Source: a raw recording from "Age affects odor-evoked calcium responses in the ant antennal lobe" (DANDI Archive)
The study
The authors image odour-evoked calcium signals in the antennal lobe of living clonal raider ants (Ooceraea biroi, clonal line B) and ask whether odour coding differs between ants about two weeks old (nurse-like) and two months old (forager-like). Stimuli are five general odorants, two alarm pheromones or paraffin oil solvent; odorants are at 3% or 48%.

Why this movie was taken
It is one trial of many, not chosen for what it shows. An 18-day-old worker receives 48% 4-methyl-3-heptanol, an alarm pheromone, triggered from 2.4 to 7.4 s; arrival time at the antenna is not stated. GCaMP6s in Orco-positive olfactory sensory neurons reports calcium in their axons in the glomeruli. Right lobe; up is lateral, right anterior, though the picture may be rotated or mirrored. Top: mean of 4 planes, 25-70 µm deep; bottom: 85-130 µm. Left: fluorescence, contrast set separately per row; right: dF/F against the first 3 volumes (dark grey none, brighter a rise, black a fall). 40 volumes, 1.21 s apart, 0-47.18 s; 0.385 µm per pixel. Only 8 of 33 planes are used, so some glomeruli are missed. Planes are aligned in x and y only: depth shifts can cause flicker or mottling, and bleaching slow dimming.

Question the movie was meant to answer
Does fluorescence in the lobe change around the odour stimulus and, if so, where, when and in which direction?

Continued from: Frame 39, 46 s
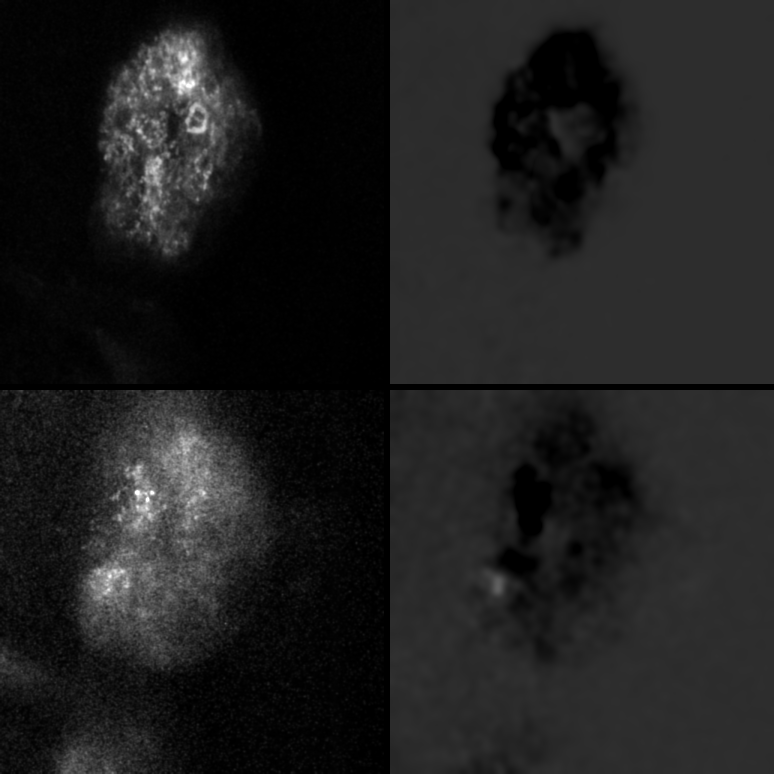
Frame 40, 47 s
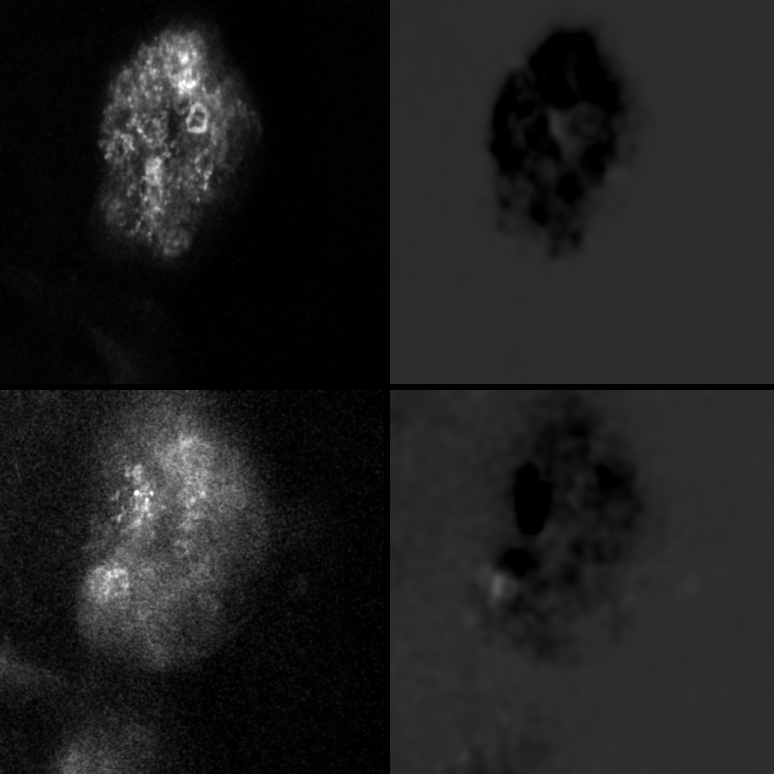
The sensory axons end the recording without a new odour response, about 40 s after the trigger ended. Little changes in this last volume, and what does is no larger than earlier flicker. The less-dimmed island around the bright-ringed shallow glomerulus narrows slightly, as displacement could produce. The rise on the bright-edged deep glomerulus stays small, on its rim and beside a fall. The compact deep cluster keeps its bright puncta and its strong reduction. A similar loss occurs in this ant's solvent trial, so the pheromone need not cause it; drift, bleaching and lower resting calcium all still fit.

Axons at the deep medial edge remain below their starting level, like the neuropil around them. Their earlier transient, appearing by 8 s, strongest around 11 to 13 s and gone by 29 s, is this trial's clearest response to 4-methyl-3-heptanol. It also occurs in another pheromone trial of the same ant, and is missing from its solvent trial. Weaker foci on the anterior side and at the posterior edge accompany it, so a few glomeruli probably responded, matching the sparse alarm-pheromone responses reported in this species. The widespread falls mostly reflect brain movement, with bleaching perhaps adding to the slow part, and are not evidence of inhibition.

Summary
In the antennal lobe, sensory axons from the antenna end in glomeruli, where odour-driven spikes admit calcium and release transmitter onto downstream neurons. At rest, several shallow glomeruli appear as bright rings, which fits terminals concentrated in an outer rind, as in honeybees (PMC4148592). After the 2.4–7.4 s trigger, axons at the deep lobe's nominal medial edge showed a local calcium signal. It was faint at 8 s, strongest around 11–13 s at about 65% above baseline, weaker by 23 s and gone by 29 s. Fainter rises on the anterior side and at the posterior edge, and a compact spot outside the lobe beyond its medial edge, accompanied it. This fits a few glomeruli responding to 4-methyl-3-heptanol, with the delay probably reflecting odour delivery.

Meanwhile the brain probably moved in depth, abruptly at 6, 18, 31 and 34 s and by smaller amounts at other times, so signal fell and partly recovered across both depths as glomerular outlines changed. A compact deep cluster fell gradually from about 10 s and stayed low to 47 s. A second rise, on a bright-edged deep glomerulus, mostly followed the appearance of its rim.

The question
Yes, fluorescence changes around the stimulus, in both directions. The clearest rise is at the deep medial edge: absent at 0 s, clear at 12 s, weak at 23 s and absent at 35 and 47 s. Displacement does not explain it well, because when the brain took up nearly the same position the patch was low at 6 s but raised at 10 s, and raised at 18 s but low at 31 and 34 s. The same focus rises with similar timing in another trial of this ant with the pheromone, and not in its solvent trial. Two other ants also show medial-edge rises to this pheromone. The weak anterior and posterior-edge rises repeat too, but the bright-edged glomerulus's rise does not repeat in this ant, so it is probably mainly movement. Falls are wider, in both depths, and several reverse within one or two volumes (18–19 s, 33–35 s), which points mainly to movement rather than inhibition. No shallow axons show a convincing rise. Unsampled glomeruli could have responded, and one solvent trial, cut at a slightly different position, is a limited control.

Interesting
1. The medial-edge signal started about 5 s after the trigger and lasted until about 29 s. A 5 s pulse delayed by that much would reach the antenna at roughly 7–12 s, so the peak may fall near the pulse's end, yet the tail is still long. This could mean lingering odour or sustained receptor firing, giving a prolonged alarm signal. Confidence in an odour response is fairly high, in sustained firing low. Odour measurements at the antenna and receptor-neuron recordings would test it.

2. A compact spot outside the imaged lobe rose and faded with the medial-edge patch, here and in the repeat pheromone trial. It may be the matching glomerulus of the opposite lobe, driven by the other antenna. Confidence that it follows the odour is moderate, in its identity low. Imaging both lobes while stimulating one antenna would test it.

3. The compact deep cluster lost signal lastingly, even when its puncta were sharp. A similar loss in the solvent trial argues against a pheromone effect; bleaching, slow drift or falling resting calcium remain. Confidence in the loss is high, in a biological cause low. Imaging without odour at several laser powers, with a calcium-insensitive reference fluorophore, would separate these.

4. The brain seemed to return to similar displaced positions, with the posterior shallow ring re-forming at 6, 10, 18, 31 and 34 s. Muscle contraction or haemolymph pumping could do this, perhaps altered by alarm. Confidence is moderate for recurrence and very low for a link to alarm. Faster volumes with simultaneous body video, comparing pheromone with solvent, would test it.

